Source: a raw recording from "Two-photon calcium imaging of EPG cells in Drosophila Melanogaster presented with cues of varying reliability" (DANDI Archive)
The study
The authors image EPG neurons, the head-direction (compass) cells of the Drosophila central complex, while head-fixed flies walk on an air-supported ball with a visual stripe and/or wind as direction cues. They ask how cue reliability shapes the head-direction signal and how cues are combined and learned.

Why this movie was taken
It is one of many recordings, not chosen for what it shows. Adult female fly 35 (60D05/GCaMP7f) has wind as its only direction cue, in closed loop (moving with the fly's own turns), after a block pairing stripe and wind. EPG axons are imaged in the protocerebral bridge, which runs across the frame; each half maps the full circle of directions. GCaMP7f brightens with calcium. Top: fluorescence, mean of 12 planes. Bottom: rise above each pixel's 20th percentile in this clip, more smoothed; leftover brain movement also shows there. 183 frames, 0 to 59.5 s, about 0.33 s each (3 volumes averaged); rigid motion correction; fixed contrast; scale not recorded; view rotated, possibly mirrored. Averaging planes removes depth. The clip is the stretch with most turning of three random ones. Cumulative heading on the ball: about 0° until 4.5 s, -98° at 9 s, -360° at 18 s, -416° at 22.5 s, -391° at 28.5 s, -536° at 36 s, -813° at 43.5 s, -758° at 46.5 s, -824° at 58.5 s.

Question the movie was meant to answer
How is EPG activity distributed along the bridge over time, and how does it relate to the fly's turning when wind is the only cue?

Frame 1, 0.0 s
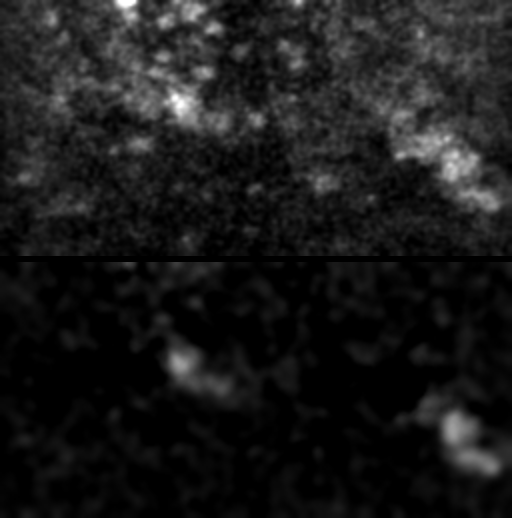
EPG neurons are the fly's compass: each has dendrites in one wedge of the ellipsoid body and sends an axon to one glomerulus of the protocerebral bridge. From other work, recurrent excitation and broad inhibition keep a single bump of activity in the ellipsoid body ring, and self-motion input rotates it as the fly turns. External cues such as wind arrive through inhibitory ring neurons and anchor it. Because each half of the bridge maps the full circle, one bump there becomes two, which should travel in the same direction along the bridge. With wind now the only external cue, the test is whether that pair still follows the fly's turning.

At this moment the compass holds one heading. GCaMP7f calcium is raised in two patches, one in the inner part of one half and the other near the outer end of the opposite half, while the remaining glomeruli stay near baseline. That spacing fits two copies of one heading signal. The ball reads about 0° until 4.5 s, so the network is probably maintaining a heading between turns. The bright spots beside the bridge are probably EPG cell bodies; most barely rise above their own baseline, so they say little about heading.

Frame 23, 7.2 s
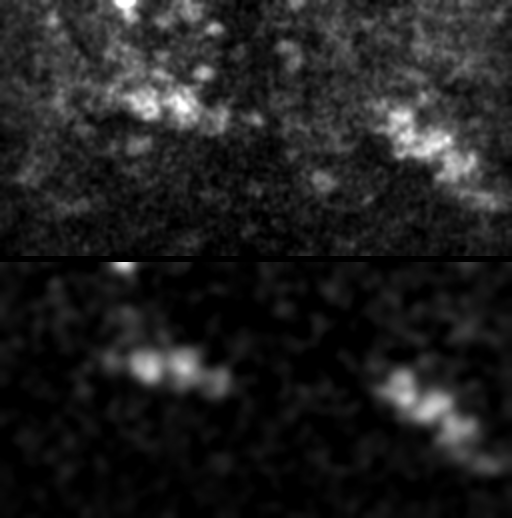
The compass starts out stable but weakly driven, slips before the fly has really turned, then gains drive as turning begins. Until about 3.6 s, with ball heading at 0°, the EPG axons keep roughly the same pair of active glomeruli while their calcium fades. This fits a stored heading with less drive, since bump amplitude is known to vary with turning speed (PMC5440168). By 4.6 s the weak bump has shifted about 1.5 glomeruli, away from the midline in the half beside the cell bodies and toward it in the other, as expected of two copies of one heading. The ball has turned about 1° by then, so a turn did not cause it; noise or wind input displacing a weak bump is likelier. A spot at the other half's outermost tip glows before and after the shift, so it is not simply a trace of the old heading.

By 7.2 s each copy is brighter, spans about three glomeruli and has moved nearly one glomerulus back toward its start, while the ball turns about 35°. In another wind-only recording of this fly, turns of this sign moved the bump this way. PEN neurons, which carry turning signals, probably push the bump and add excitation. Wind shifts with the turn too, so this movement alone cannot separate wind from self-motion.

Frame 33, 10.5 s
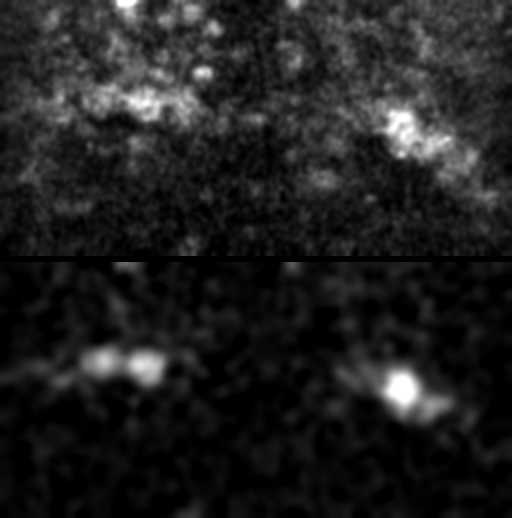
The compass first follows the turn while losing drive, then moves against it as drive returns. From 7.2 to 8.2 s, EPG calcium falls in both halves of the bridge, and what remains leans forward, the way this fly's turns in this direction move the bump: toward the midline in the half beside the cell bodies and toward the outer end in the other. The ball turns 61° between 7.5 and 9 s, so PEN input probably still pushes the weak bump.

Activity returns by 9.5 s, still weighted that way, and both copies then reverse within about a second. By 10.5 s they lie about one glomerulus behind their 7.2 s position, although the ball has kept turning forward, from -98° at 9 s to -124°. A listed turn cannot explain this. The compass has probably slipped, its offset from the ball changing by well over 90°, perhaps because the drop in drive left the bump easy to displace or because wind input favoured another position.

Calcium is now concentrated in one glomerulus in one half and two similar ones in the other. The two maps are known to be offset by half a glomerulus (PMC9477501), which could explain this. Renewed excitation with strong inhibition probably sharpens the bump.

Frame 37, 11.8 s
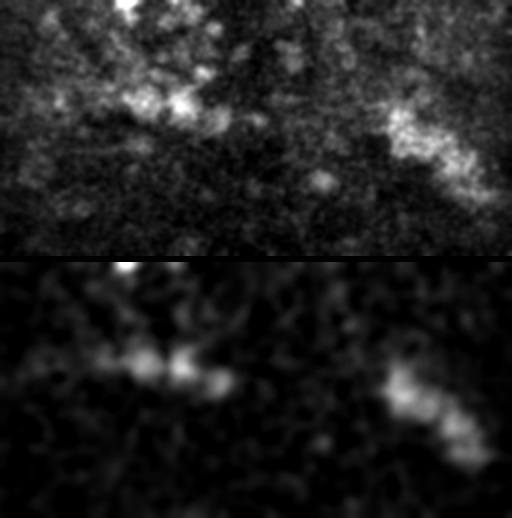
The compass holds its heading for about half a second, then turns round and rotates forward, recruiting EPG neurons ahead of the bump before releasing those behind. Both copies stay nearly fixed until 11.1 s. At 11.4 s calcium rises in the next glomeruli, toward the midline in the half beside the cell bodies and toward the outer end in the other, while the old peaks are still bright. By 11.8 s those peaks have dimmed and each copy is a lower, broader band centred roughly one glomerulus further on, undoing the backward slip that ended at 10.5 s.

PEN input probably excites the leading side while ring-wide inhibition quiets the trailing side; slow GCaMP decay and volume averaging would add to the breadth, so the bump itself may be narrower. A glomerulus represents about 45°, so this shift of about 55° fits the ball's 72° forward turn between 10.5 and 12 s in direction and roughly in size. The hold followed by a step suggests the turn came in a burst after 11 s, or that the compass lagged its start.

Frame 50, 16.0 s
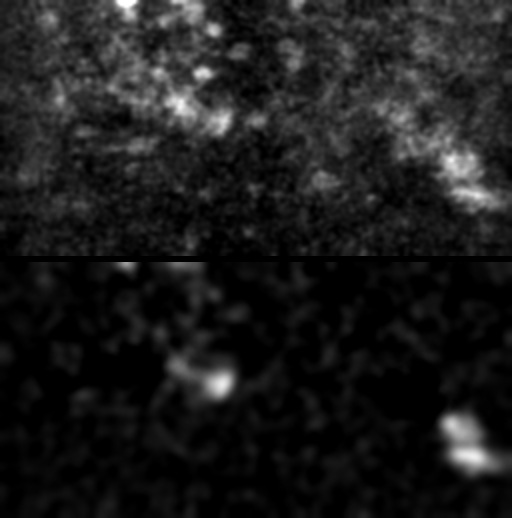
The compass waits with a broad, weak bump while the fly nearly stops turning, then rotates and sharpens. Until 13.7 s, EPG calcium stays spread over about three glomeruli per half. It dims and withdraws slightly from the inner end of the half beside the cell bodies and the outer end of the other, a small paired slip back. Calcium recovers by 14.7 s; by 16.0 s both copies have advanced to those same ends and narrowed to one or two bright glomeruli, while those behind have fallen to near baseline.

Because the breadth lasted about 3 s, slow GCaMP decay cannot be its main cause, as I suggested earlier; weak drive or loose inhibition is likelier. Renewed PEN drive probably moved and strengthened the bump, and the inhibition it recruits silenced the trailing EPG neurons.

The timing fits the ball, which turns only 18° between 12 and 13.5 s and then 73° forward in the next 1.5 s. The bump's advance from 13.7 s is about 1.5 glomeruli, or roughly 65–70°, against some 80° on the ball, so here the compass follows the turn closely.

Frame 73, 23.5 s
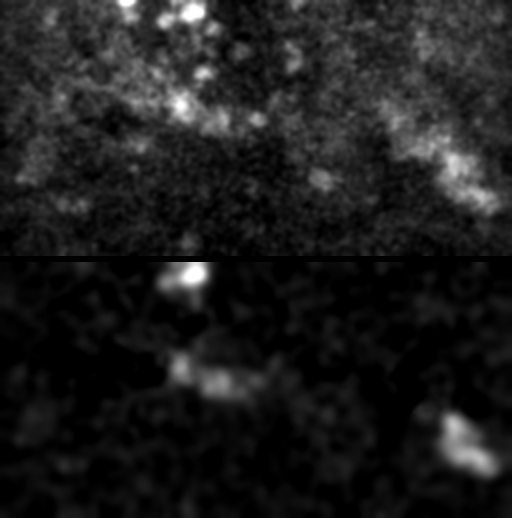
The compass settles after the fast turn, then loses drive and recovers slightly farther round. After a small slip back at 17.3 s, the EPG copies again favour the inner glomeruli of the half beside the cell bodies and the outer end of the other. This resembles the starting pattern, and the ball is back at its starting direction, -360°, at 18 s. The bump reached this place by moving back and forth over about half the map, not by travelling round it, so the match does not show that it tracked a full turn.

Between 19.9 and 20.6 s both copies spread backward, and by 20.9 s calcium collapses in both halves, probably from reduced network drive. From 21.3 s it returns closer to the midline in one half and at the outer end in the other, with a faint rise at the first half's outer end, probably the circular map wrapping round. The forward direction fits the ball's slow 25° turn from 19.5 to 22.5 s. At 23.5 s both copies broaden backward, as the ball begins a 28° counter-turn.

Two cell bodies brighten, dim during the collapse and brighten again, so I was wrong to dismiss the somata: these are probably EPGs tuned near this heading.

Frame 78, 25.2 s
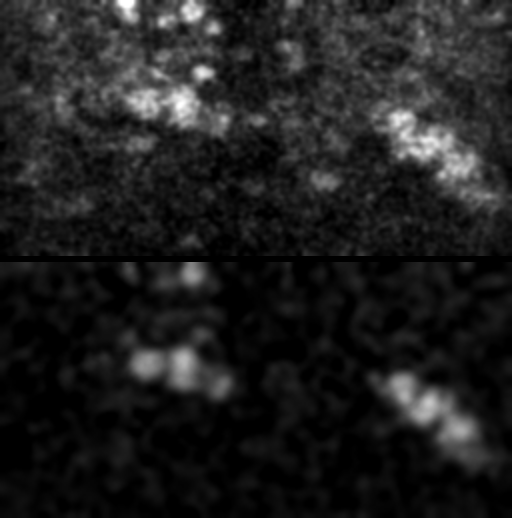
The compass now rotates backward, at first with the counter-turn I suspected at 23.5 s. EPG calcium spreads away from the midline in the half beside the cell bodies and toward it in the other, while the inner and outer ends left behind dim. By 25.2 s each copy has moved about one and a half glomeruli from its 22.9 s position and covers three of similar brightness. The opposite-side PEN population probably now drives the bump, recruiting new EPGs before inhibition silences the old ones.

The move is uneven: it starts by 23.9 s, pauses at 24.8 s, when some of the leading glomeruli fade slightly, then resumes. The direction fits the ball's 28° counter-turn between 22.5 and 24 s, but the bump travels nearer 70° and is still going at 25.2 s, although by 25.5 s the ball has swung forward again. The fly may have counter-turned farther after 24 s before swinging back, or the compass overshot.

The brightest cell body fades as the bump leaves, supporting its tuning to the earlier heading. Wind and self-motion remain inseparable.

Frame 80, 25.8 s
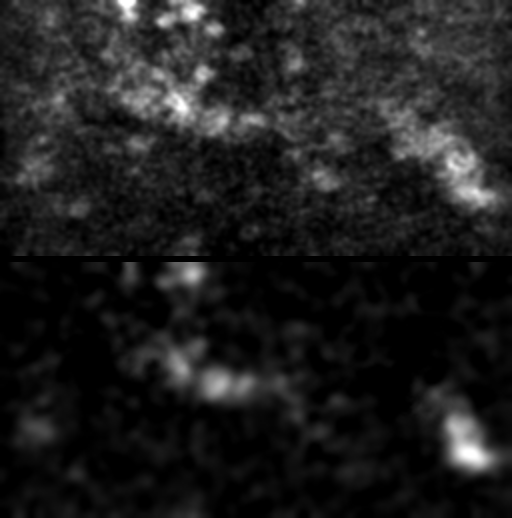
The compass turns round again as the fly swings forward, and within about 0.7 s undoes most of the backward rotation. By 25.5 s EPG calcium is already dropping in the trailing glomeruli of both halves while the other half's outer end brightens. By 25.8 s the copy beside the cell bodies has moved one glomerulus or slightly more toward the midline, and the other is concentrated in its outermost one or two glomeruli. A weak rise at the first half's outer end fits the map wrapping round, as at 22.2 s.

PEN drive has probably swapped sides, with ring-wide inhibition clearing the old position quickly. The outer-end copy is clearly the brighter, but the same glomerulus was also bright while the bump sat still near 22 s, so this need not mean unequal PEN drive.

The ball turned 100° forward between 24 and 25.5 s, so this rapid reversal is best read as the compass following a real, brief turn rather than correcting an overshoot. The bump follows within a fraction of a second, though wind shifts with the same turn and could contribute.

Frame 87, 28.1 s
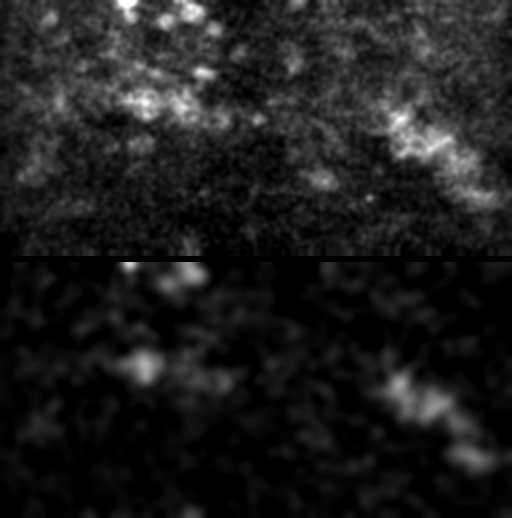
The compass completes its forward swing, then rotates backward with the fly and loses drive. At 26.2 s the EPG copies are compact, near the midline in the half beside the cell bodies and at the outer end of the other; that first half's outer end brightens clearly too, strengthening the case for the map wrapping round. Between 26.5 and 26.8 s both copies spread backward over three or four glomeruli. By 28.1 s the peaks lie roughly two glomeruli back, and calcium is weaker.

The opposite-side PEN population probably recruited the new EPGs, but inhibition suppressed the old ones incompletely. A remnant at the other half's outer end persists over a second, whereas trailing calcium cleared in about 0.3 s at 26.2 s, so indicator decay alone is unlikely.

The move fits the ball in direction and size: it turns back 96° between 25.5 and 27 s, and the bump moves about 75–90°. The ball then holds near -391°, as the drive fades. Because the ball is now almost where it was at 24 s, while the bump sits about one glomerulus farther back, the compass has probably slipped a little during the excursion.

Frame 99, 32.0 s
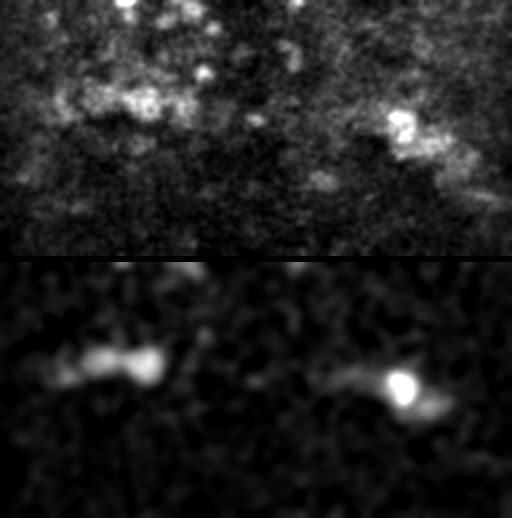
The compass wavers between two neighbouring headings, then one wins, against the direction of the fly's turn. At 28.4 s, with the bump weak, the other half's outer end and the first half's outer end glow again, a flicker of the heading held at 26.2 s. Through 30.7 s EPG calcium is weak and spread over three or four glomeruli per half. Its weight swings forward at 30.1 s, back at 30.7 s and forward again by 31.4 s, when the half away from the cell bodies has its brightest calcium near its outer end. The ball moves only 2° between 30 and 31.5 s, so the later swings are probably the network's own instability.

By 32.0 s those forward glomeruli are near baseline and both copies are brighter, peaking two to three glomeruli back. The glomerulus that now dominates was already partly active at 31.4 s, so this looks more like winner-take-all selection than a smooth sweep: renewed drive probably strengthened one side of a broad bump, and the inhibition it recruits silenced the other.

The ball shows no matching counter-turn: it is still at 31.5 s and 64° farther forward by 33 s. This backward shift is therefore more likely a compass slip or a jump favoured by wind input. A forward wrap would need over 200° in 0.65 s, which is less likely.

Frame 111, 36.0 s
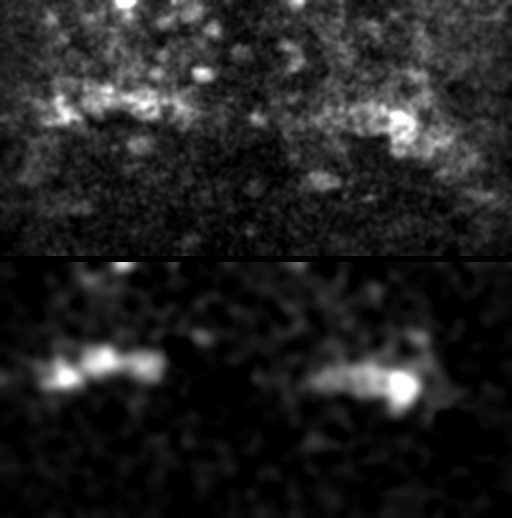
The compass drifts forward with the fly, loses drive, then returns and moves backward against it. By 33.3 s EPG calcium has spread toward the midline in the half beside the cell bodies and toward the outer end in the other, while the strongest glomeruli dim. This shift, about one glomerulus, fits the ball's 64° forward turn between 31.5 and 33 s. The forward glomeruli fade from 34.0 s; by 36.0 s the bump is strong again, broad, and centred about one glomerulus behind its 32.0 s position. In the half away from the cell bodies, one glomerulus dominates for most of this, while activity beside it switches from its outer to its inner side. PEN input and inhibition probably reweight a broad bump more than they slide a fixed shape.

The later movement disagrees with the ball, which turns another 45° forward between 33 and 36 s while the bump slips about one and a half glomeruli back. The slip is gradual and nearly equal in both halves, so a wrap round the far side of the map is unlikely. The heading signal stays coherent but loses its offset from the ball, perhaps because slow turning gives PEN neurons too little drive to hold it against wind input or drift.

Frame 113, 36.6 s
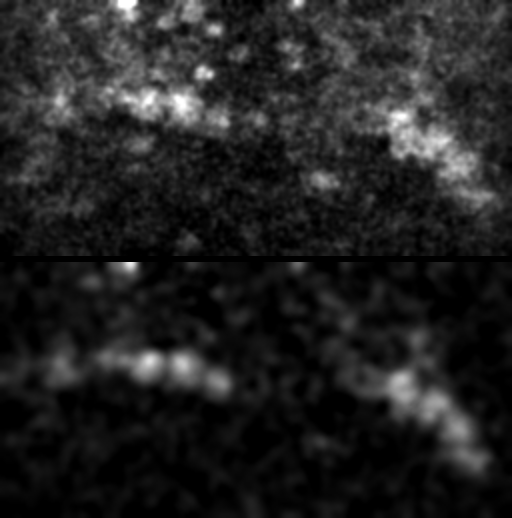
The compass rotates forward again, quickly, as the ball begins its largest listed turn. By 36.3 s EPG calcium has dropped in the glomeruli that were strongest, with only a faint rise in the next ones ahead. Most of the shift comes in the next 0.3 s: by 36.6 s activity centres one to two glomeruli nearer the midline in the half beside the cell bodies, and a similar distance toward the outer end in the other. The matched movement supports rotation of one heading signal rather than independent changes in the two halves.

PEN input probably recruited the leading EPGs while inhibition cut the trailing ones. A weak trailing remnant may be indicator decay. Each copy is dimmer and covers three or four glomeruli, probably partly because a moving bump is blurred by volume averaging.

The direction fits the ball's 277° turn from 36 to 43.5 s, but roughly 45–90° in 0.65 s outpaces its 37°/s average, suggesting a burst of turning or a compass correction.

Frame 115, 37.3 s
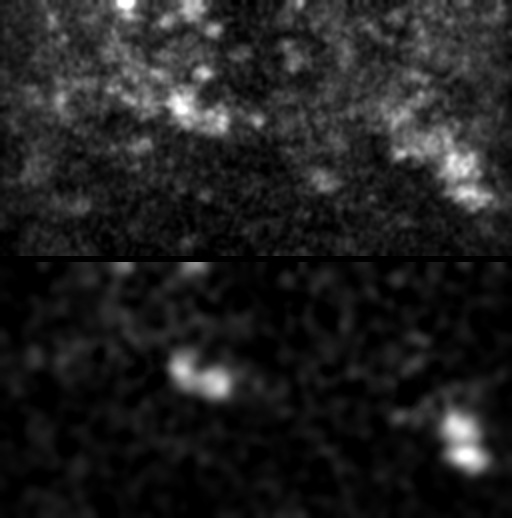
The compass finishes its forward step and sharpens into a compact bump. By 36.9 s EPG calcium has collapsed behind the bump in the half beside the cell bodies, leaving two inner glomeruli, while the other half still keeps a dimmer trailing shoulder. By 37.3 s that shoulder is almost gone too, and the two outermost glomeruli have become the brightest in the bridge. Each copy's centre moves forward by about one glomerulus, mostly in the first 0.3 s.

The leading EPGs were already active at 36.6 s, so the shift comes from reweighting: recurrent excitation and probably PEN input strengthen them, and the inhibition they recruit silences the rest. The quick narrowing as movement slows supports my view that the earlier breadth was partly transitional.

The direction still matches the ball, but the size does not. Since 36.0 s the bump has advanced two and a half to three glomeruli, well over 100°, while the ball has turned about 52° by 37.5 s. A compass correction on top of the turn is therefore likelier than a burst of turning alone. Unlike at 26.2 s, the first half's outer end stays dark, so this narrower bump shows no wrap.

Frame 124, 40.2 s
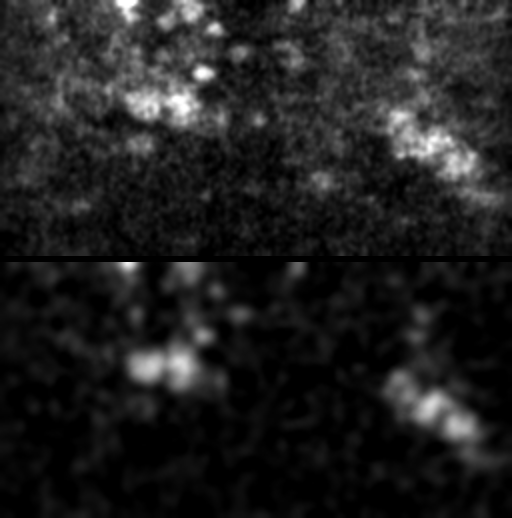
The compass swings between two neighbouring headings and ends behind where it began, while the fly turns rapidly forward. By 37.9 s EPG calcium spreads backward over three or four glomeruli in both halves, away from the midline beside the cell bodies and inward from the other half's outer end. By 38.6 s it has contracted into the forward glomeruli, where it stays through 39.2 s. It then spreads back again, and by 40.2 s the foremost glomeruli have dimmed, leaving both copies about one glomerulus behind 37.3 s.

Because the new EPGs become active before the old ones fall silent, alternating PEN drive probably reweights a broad bump, with ring-wide inhibition sharpening it at the forward position.

The ball turns 107° forward between 37.5 and 39 s, then stays within about 10° until 40.5 s. The return to the forward site by 38.6 s has the right direction, but at 39.2 s the bump sits almost exactly where it was at 37.3 s, and its later move backward has no matching counter-turn. Unless the compass had already run ahead with its 37.3 s step, it has lost most of this turn. Returning to the same forward site could reflect wind anchoring.

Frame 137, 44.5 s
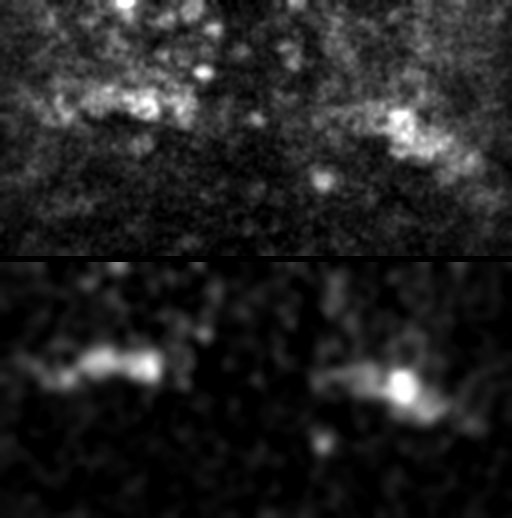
The compass makes a small forward excursion, then moves backward over about 3 s as drive returns, at first against the fly's turn and then with it. At 41.5 s EPG calcium leans toward the midline in the half beside the cell bodies and toward the other half's outer end. By 42.5 s it leans back, and by 44.5 s each copy lies one to two glomeruli behind 40.2 s. The foremost glomeruli fade as trailing ones gain, and one glomerulus away from the cell bodies dominates from 43.8 s. PEN drive has probably swapped sides by then, and recurrent excitation strengthens the bump.

The ball turns a further 125° forward between 40.5 and 43.5 s, yet the bump ends that period nearly one glomerulus farther back, so the compass slipped from the ball. Only the part after about 43.8 s fits: the ball counter-turns 56° between 43.5 and 45 s. A very fast sweep round the map could be missed, but none is visible.

A spot beside the bridge brightens too, possibly the cell body of an EPG tuned near this heading.

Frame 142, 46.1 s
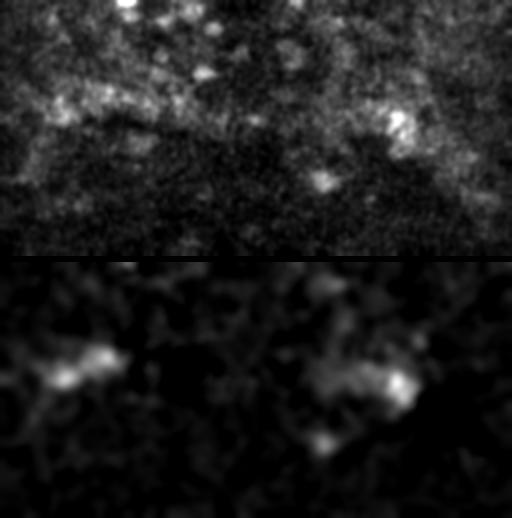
The compass keeps rotating backward by roughly one glomerulus, then holds its new heading while its drive falls. In the half beside the cell bodies, EPG calcium climbs in an outer glomerulus from 44.8 s while the innermost active one fades; by 45.4 s that trailing glomerulus is near baseline and two similar ones remain. In the other half the same glomerulus stays dominant, but its outer shoulder is gone by 45.4 s and only weak activity remains on its midline side. PEN input is probably still pushing the bump backward as inhibition clears the trailing EPGs. Both copies then stay put and dim to 46.1 s.

The ball finishes its 56° counter-turn by 45 s and stays within 1° to 46.5 s. The compass stops about half a second later, which GCaMP kinetics and volume averaging could partly explain, and its fading drive fits the end of turning. Having moved about 65° since 43.8 s, it can still follow a turn even if its offset from the ball slipped earlier, though wind and self-motion would produce the same shift.

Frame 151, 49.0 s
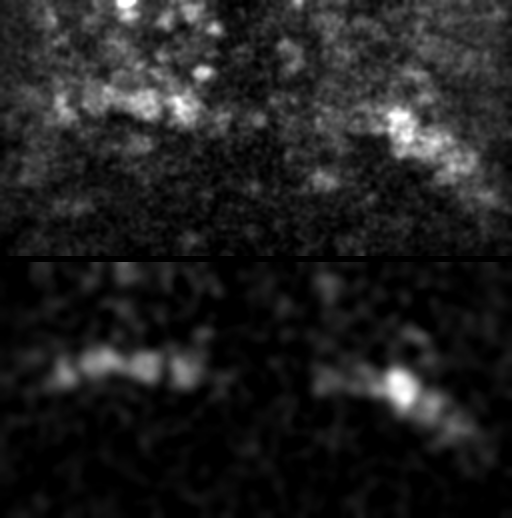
The compass loses most of its drive while the fly is not turning, activates a second heading, and recovers as a broad bump across the gap. Until 47.7 s the EPG copies fade in place, with the ball steady near -759°. At 48.1 s, with the old bump weakest, calcium appears about four glomeruli ahead, near the midline in the half beside the cell bodies and at the other half's outer end. The pairing argues for a real second heading. By 48.4 s it has begun spreading back toward the old bump, and by 49.0 s four glomeruli are similarly active in the first half, while one dominates the other with shoulders on both sides.

Weak drive probably recruited too little ring-wide inhibition to silence the rival. Wind input may have favoured it.

The centre ends about one glomerulus forward. That fits the ball's 44° forward turn between 48 and 49.5 s, so the brief second heading may have been the network's unstable response to turning resuming. The spot beside the bridge fades too, supporting its identity as an EPG soma tuned to the earlier heading.

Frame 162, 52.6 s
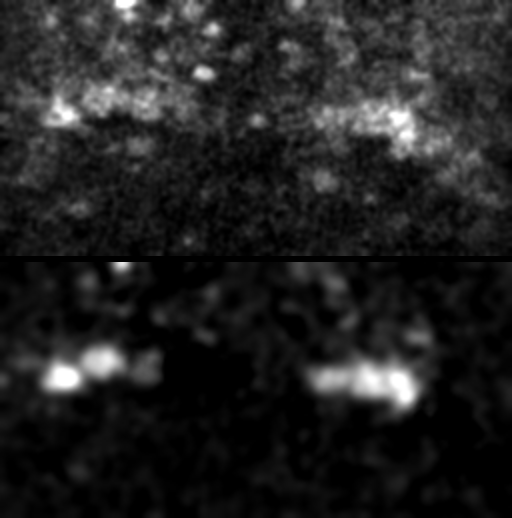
The compass holds one heading through a fall and recovery in drive, edges forward, then rotates backward with the fly. By 49.7 s EPG calcium has dropped across both halves and the foremost glomeruli are near baseline, so the second heading I described at 49.0 s did not take over. By 50.3 s activity returns in the same middle glomeruli. At 51.3 s the next glomeruli forward gain strength in both halves, a small paired step that fits the ball's 19° forward turn between 49.5 and 51 s.

Drive falls again by 52.0 s, with the weak bump still leaning forward. By 52.6 s calcium is strong about one to two glomeruli back: the outer two glomeruli dominate beside the cell bodies, and three toward the midline in the other half, while the forward ones are nearly silent. A weak bump recruits less inhibition and is probably easier to displace, so PEN or wind input could shift it quickly.

The ball counter-turns 54° between 51 and 52.5 s, so this reset matches the fly's movement in direction and roughly in size, with the bump moving about 65°. It needs no compass slip, although most of the bump's shift comes late in that turn.

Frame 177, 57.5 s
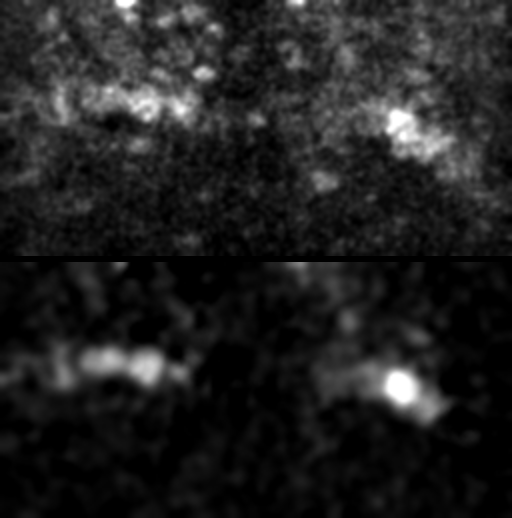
The compass holds its reset heading for over 4 s, then steps forward behind the fly. EPG calcium stays in the outer two glomeruli of the half beside the cell bodies and in about three of the other. Its weight leans back at 53.6 s, forward by 54.9 s and back again by 55.9 s, with both halves wavering together. At first this stability fits the ball, which moves only 3° between 52.5 and 54 s. It then turns forward steadily, by 64° to 57 s, yet the bump's average position barely changes.

Between 56.9 and 57.5 s both copies move nearly one glomerulus. The outermost active glomerulus beside the cell bodies dims as the next one inward gains, while the other half loses its midline-side activity and gains an outer shoulder. PEN input probably favoured the leading EPGs as inhibition cut the trailing ones.

The direction and size of the step are right for the accumulated turn, but it comes up to 3 s after the turn began. Slow turning at about 21°/s may leave a strong bump stuck until enough drive builds up, or wind input may hold it and then release it; neither input is measured here.

